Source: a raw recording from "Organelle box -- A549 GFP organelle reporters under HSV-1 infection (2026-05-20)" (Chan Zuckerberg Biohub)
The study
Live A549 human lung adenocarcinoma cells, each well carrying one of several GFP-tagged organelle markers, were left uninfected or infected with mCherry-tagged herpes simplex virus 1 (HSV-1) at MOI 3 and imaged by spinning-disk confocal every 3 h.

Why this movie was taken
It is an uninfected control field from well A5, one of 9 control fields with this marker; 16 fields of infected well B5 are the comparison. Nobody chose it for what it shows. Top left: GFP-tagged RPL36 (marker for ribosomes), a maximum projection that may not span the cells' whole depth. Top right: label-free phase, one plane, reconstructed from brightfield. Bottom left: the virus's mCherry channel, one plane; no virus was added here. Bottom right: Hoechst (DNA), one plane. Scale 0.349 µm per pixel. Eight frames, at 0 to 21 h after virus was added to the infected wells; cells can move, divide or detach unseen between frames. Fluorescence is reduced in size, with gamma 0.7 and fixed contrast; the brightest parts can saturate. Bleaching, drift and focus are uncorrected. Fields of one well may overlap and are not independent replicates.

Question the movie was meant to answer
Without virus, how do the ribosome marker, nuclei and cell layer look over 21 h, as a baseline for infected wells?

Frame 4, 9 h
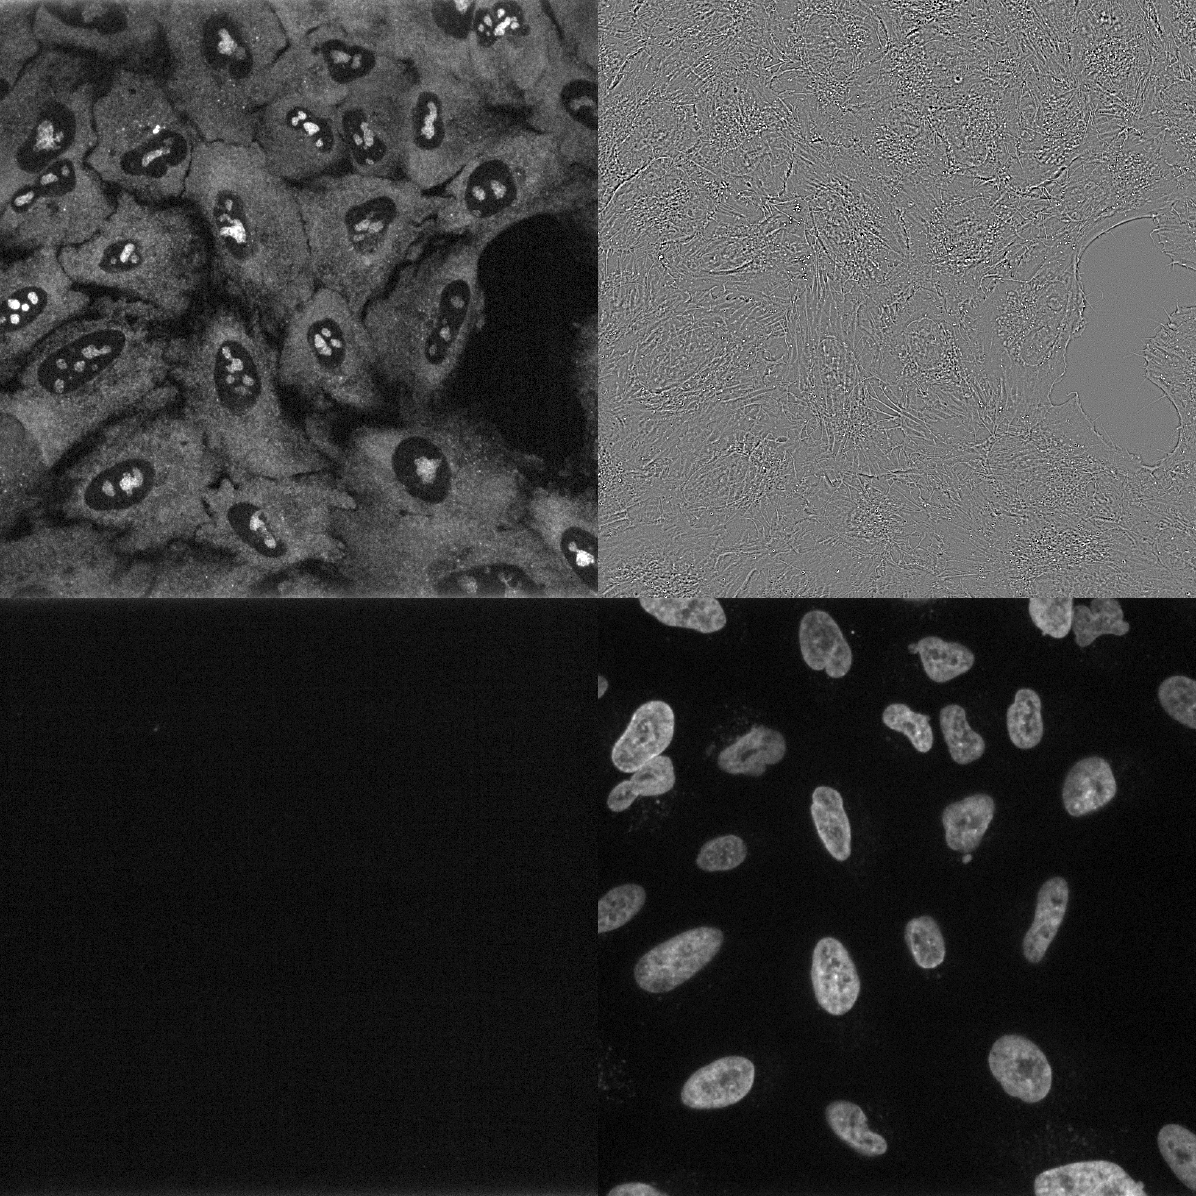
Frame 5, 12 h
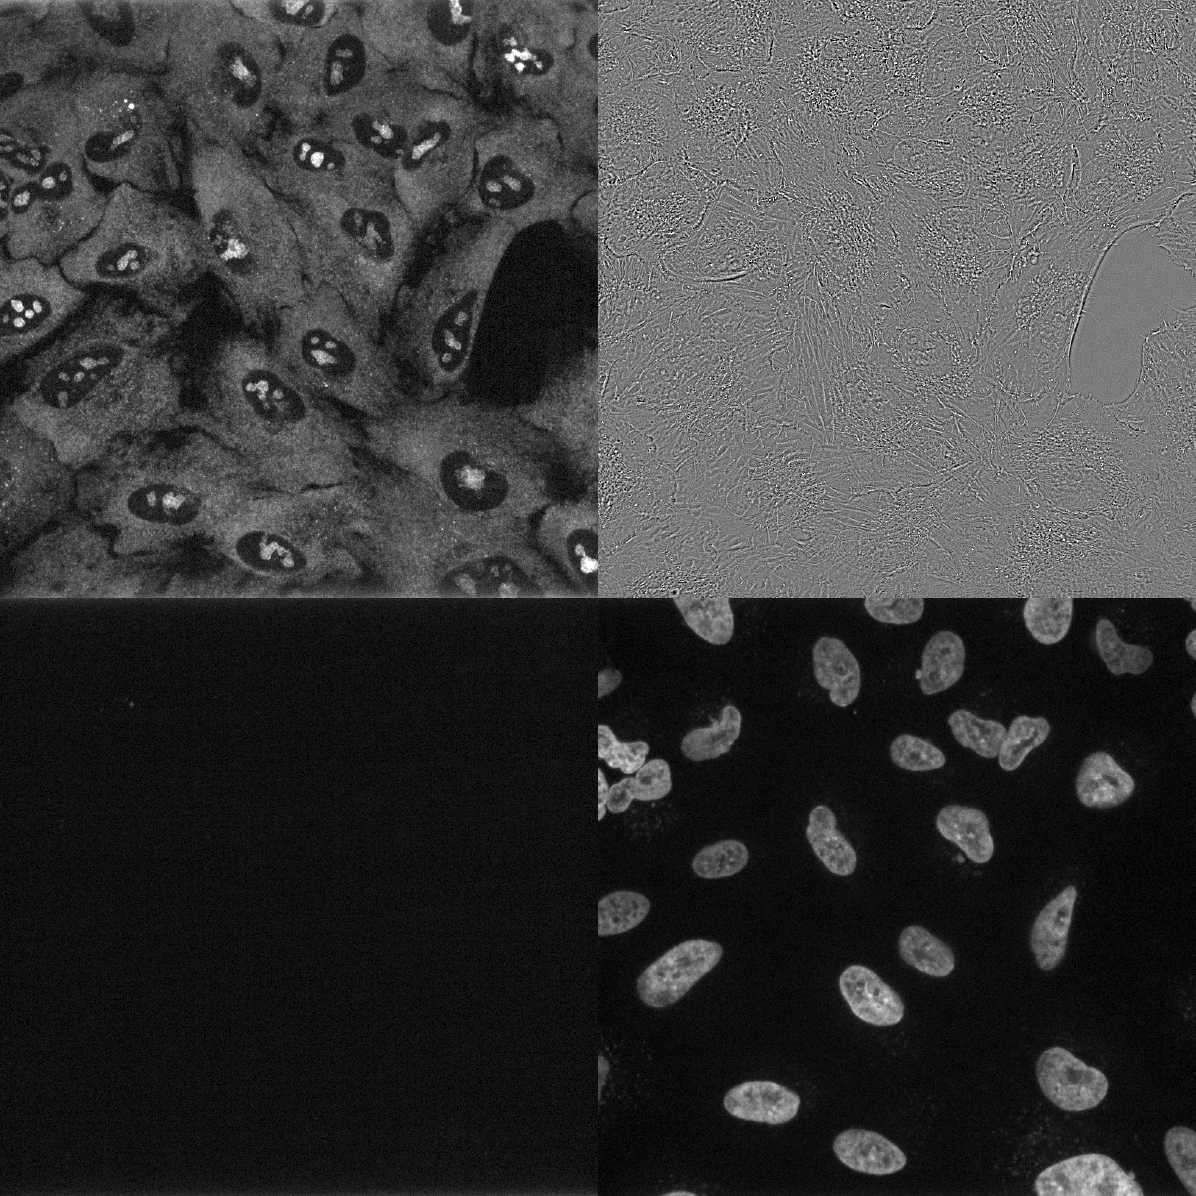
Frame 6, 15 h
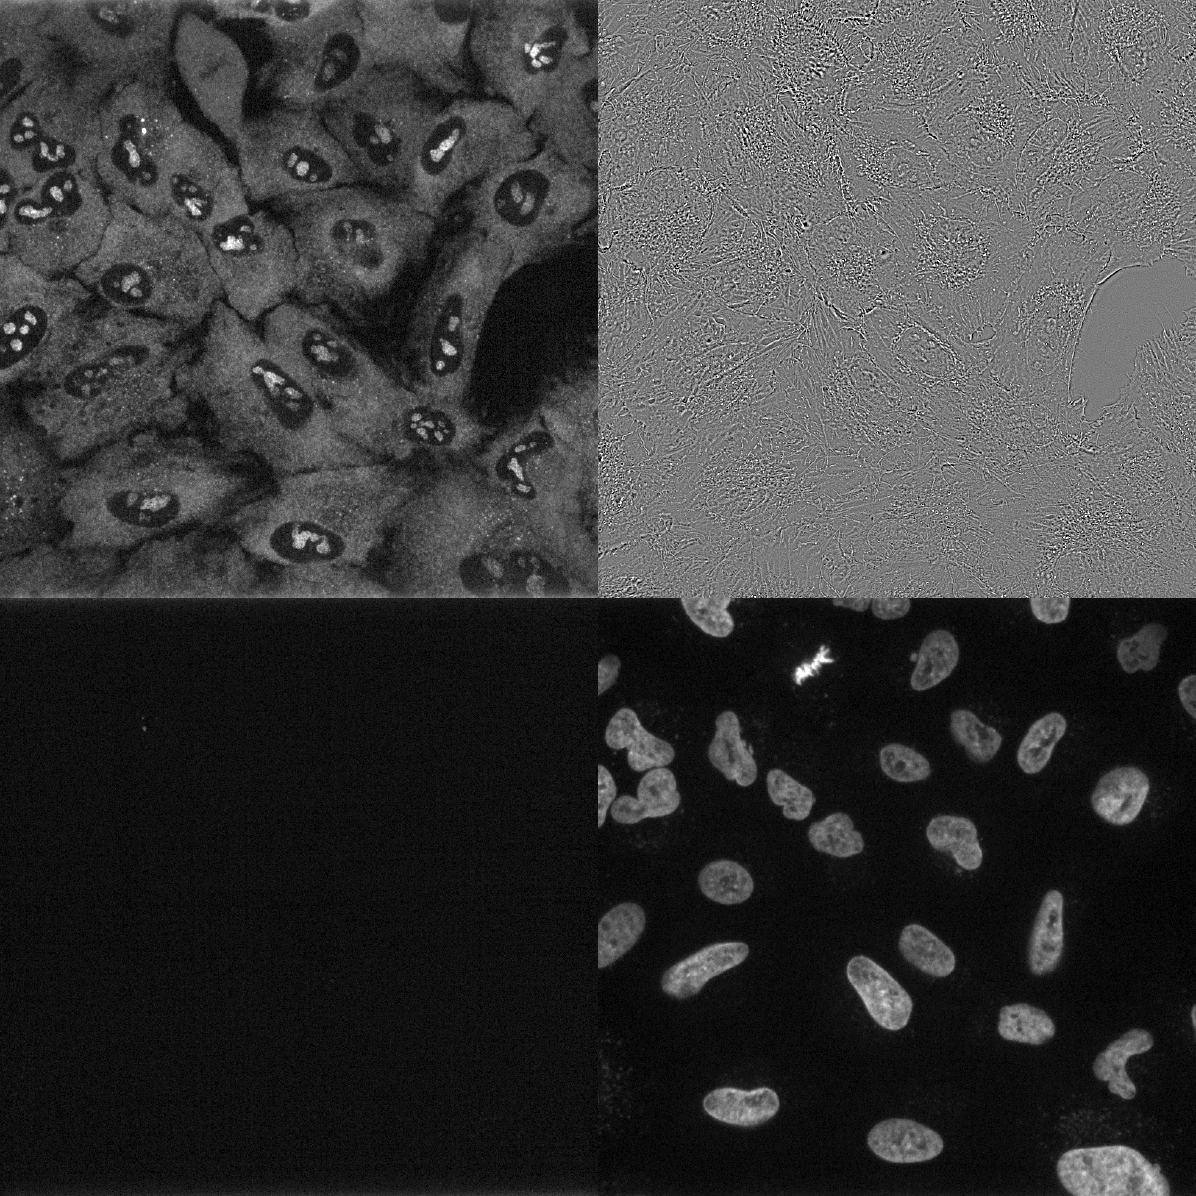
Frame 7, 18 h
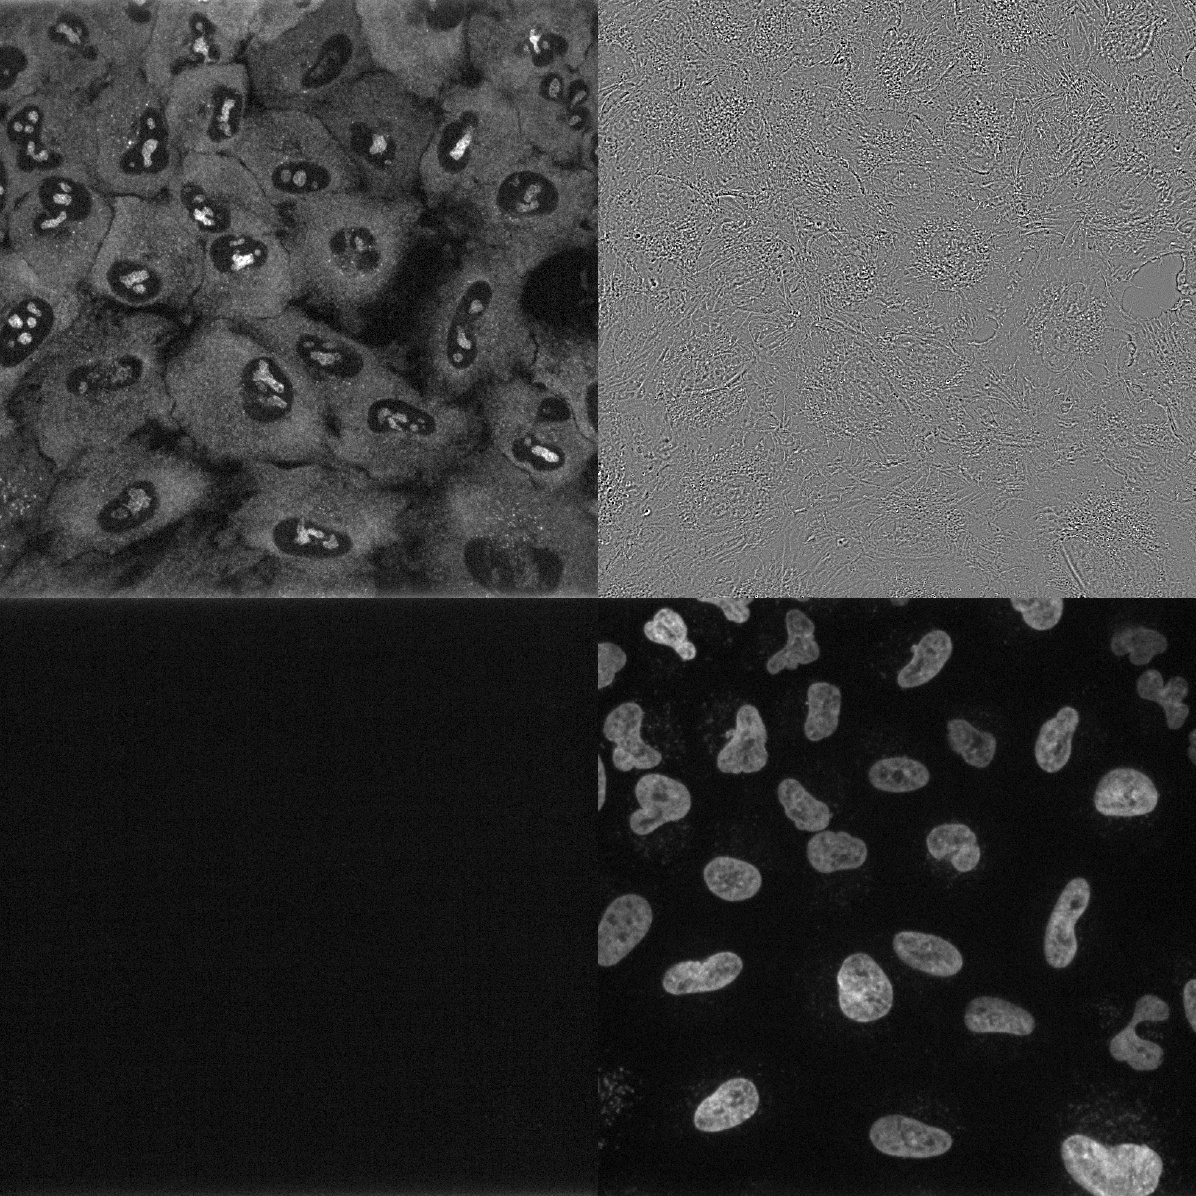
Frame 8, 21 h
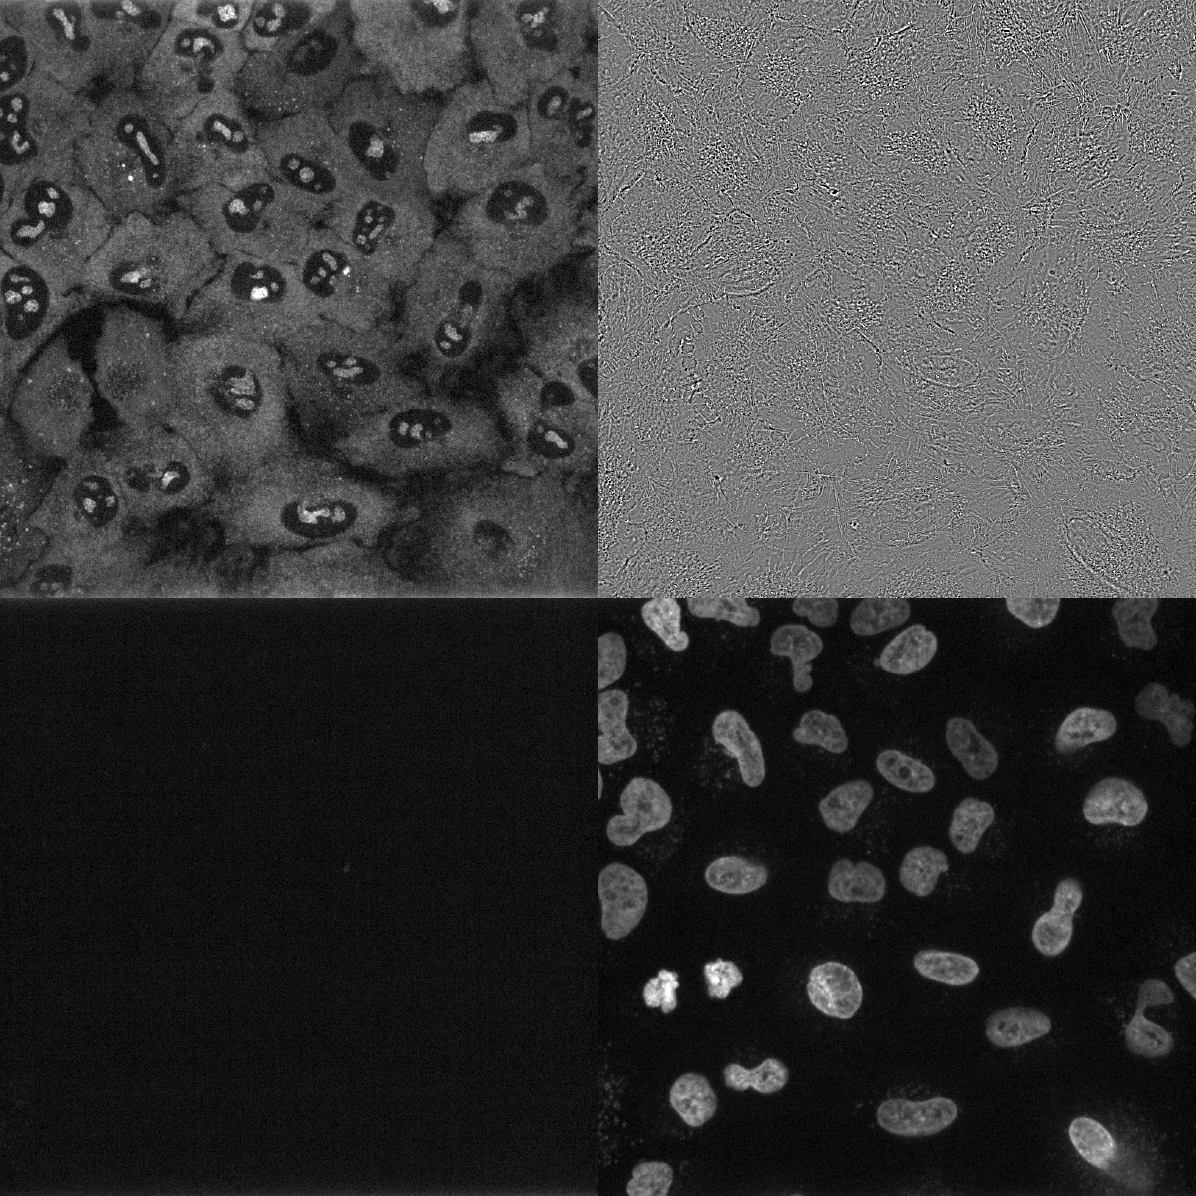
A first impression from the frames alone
RPL36 is weak in the nucleoli of a nucleus with no condensed chromosomes, before probable division. Seen: this bilobed nucleus has dim RPL36 nucleoli at 18 h, and appears already weak at 15 h, while neighbouring nucleoli stay bright. Its Hoechst signal shows an intact interphase outline, not condensed chromosomes. By 21 h two small nuclei with distinct nucleoli probably replace it. Established: nucleoli normally disassemble around prophase and rebuild in telophase/early G1, which is short compared with 3 h sampling. Inference: if the dimness really spans 15-18 h, nucleolar RPL36 fell well before mitosis, through slower ribosome assembly, a G2 delay or nucleolar stress, and then recovered in the daughters. This qualifies my summary statement that all interphase cells have bright nucleoli, and it would matter for scoring infected wells. A nucleus lying unusually high or low, or overlap by bright cytoplasm in the projection, could mimic it.

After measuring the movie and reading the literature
Nucleolar ribosome marker dims before one division
In one uninfected lung cancer cell the ribosome marker in the nucleolus became about half as bright relative to the cytoplasm for several hours before a probable division, but 21 dividing cells showed no significant general dimming and most cells with the same fall were not seen to divide.

The idea that the nucleolus dims before division did not pass its main test. Across 21 divisions in four control fields, mothers in the last sample before division were not significantly dimmer than neighbours (median rank 0.30, p = 0.22; matched for DNA signal p = 0.56). Raw stacks and finer sampling, which the question also needs, are not available here.

The single-cell observation is right. The cell lies centre-right in an uninfected sheet. At 6 h its nucleoli were three times as bright as its cytoplasm, the middle of its field. The ratio fell to 2.0 at 9 h and 1.4 at 12 h and stayed at 1.3-1.5 to 18 h, in the lowest sixth, with steady cytoplasm. Hoechst showed an uncondensed, bilobed nucleus at 12, 15 and 18 h. At 21 h two equal nuclei lay there, probably daughters, with partly recovered nucleoli of about 1.7. The fall starts earlier than reported.

It need not be a loss of protein. The dim nucleoli covered more area, and their summed signal relative to the field went only from 0.88 at 6 h to 0.85 at 12 h and 0.69 at 18 h. In the 21 mothers, summed signal was average (rank 0.50) while nucleolar area was large. Spreading in a large nucleus fits as well as loss. The projection could contribute: cytoplasm covers part of the nucleus at 15-18 h, and Hoechst focus changed between 9 and 12 h. At 12 h, though, the nucleus is sharp and clear and already dim.

Evidence on both sides of a link to division: 11 of 21 mothers ranked at or below 0.30, including all 4 in field A_5_0, but 5 of 21 ranked at or above 0.70. Of 23 comparable falls, 2 were followed by division, one being this cell; 6 were not within three further intervals, 14 reached the end undivided and 1 was lost. Of 105 of the dimmest nuclei, 33 stayed dim without dividing. A neighbour dimmed further and had not divided by 21 h.

The nearest known work shows rRNA synthesis shutting down gradually towards metaphase and restarting at telophase (PMC9606689), and processing factors leaving nucleolar chromatin first in prophase (PMC8823707). What is left as new is one cell, low for at least 6 h before a probable division. Its cause (slower assembly, G2 delay or stress) is untested.

Practical point, from four fields of one well: a single dim nucleolus does not show infection. In the one infected field measured, the median ratio fell much more as virus signal rose.

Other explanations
1. A real G2-associated fall in nucleolar RPL36 concentration in a subset of cells (about 15%). For: 11 of 21 mothers at rank <= 0.30 (post-hoc binomial p = 0.026); 9 of 120 tracked nuclei at rank <= 0.30 divided next versus 11 of 345 above it (p = 0.064). Against: the rank tests without a chosen cut are null; 5 of 21 mothers are at rank >= 0.70; summed signal in mothers is average. The lower concentration may be dilution in large G2 nuclei and nucleoli, not loss.
2. Projection or depth as the main cause (about 15%). Could the maximum projection have produced it? Partly, yes. It may not span the nucleolus, cytoplasm above the nucleus can overwrite it at 15-18 h, and the Hoechst focus of this nucleus changed between 9 and 12 h. Against: at 12 h the nucleus is dark and clear, Hoechst is sharp, and nucleoplasm/cytoplasm is 0.20, within the field's range. Raw stacks would decide.
3. Prophase disassembly: rejected for 12-18 h; chromatin is uncondensed in all 3 frames.
4. Field-wide decline or bleaching: contributes (median nucleolar level 0.612 at 6 h to 0.372 at 21 h) but does not explain the rank fall.
5. Virus: unlikely; no virus was added and median mCherry stays 0.019-0.021 in this movie.
6. Wrong track or daughters: unlikely; one nucleus at that place from 9 to 18 h and a matched pair at 21 h.

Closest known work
Nearest: PMC9606689 (passages opened): live single-cell imaging of rRNA synthesis; Pol I transcription is gradually shut down from interphase to metaphase and restarts from anaphase to telophase. Same: live nucleolar output falls towards mitosis and recovers. Differs: rRNA, Pol I, fibrillarin and NPM1 rather than RPL36, 5-min sampling around envelope rupture.
PMC8823707 (passages opened): chicken DT40; ribosome-biogenesis factors leave chromatin earliest in prophase, before visible condensation. Differs: minutes after release from G2 arrest, chromatin proteomics.
PMC1885954 (passages opened): HeLa RPL27-GFP; nucleolar pool recovers to about 80% within 100 min of bleaching and cycles with nucleoplasm; no consistent rise of nuclear ribosomal protein in interphase. The passages read report no fall before mitosis.
PMC7397901 (passages opened): nucleolar proteome in fixed interphase and mitotic cells; no live pre-mitotic series.
Left as new: only one A549 cell in which RPL36 concentration is low for at least 6 h before a probable division; no such report was found.

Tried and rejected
- Hoechst defocus as the cause: sharpness average or better at 12-18 h, but poor at 6-9 h, so not wholly excluded.
- Brighter cytoplasm: ring level flat 6-18 h.
- General pre-mitotic dimming: 62 automatic split candidates and a mitotic-figure screen gave 23 mothers chosen from Hoechst; GFP was visible on the sheets of the first 48, so selection was not blind. Two misassigned mothers were dropped; with them p = 0.086, without them 0.22. The mitotic-figure sheet showed only the first 28 objects, so some divisions may be missed.
- Rank <= 0.30 cut (p = 0.026) and dim-versus-bright division rate (p = 0.064) were post-hoc.
- Positive check: in infected field B_5_5 the median ratio falls from 2.5 to 1.1 as mCherry rises, 12 to 21 h; the metric detects a nucleolar change.
- Limits: one control well, possibly overlapping fields, simple segmentation, nearest-neighbour links, no raw stacks. Some falls in a check may be link errors or unrecognised early mitosis.

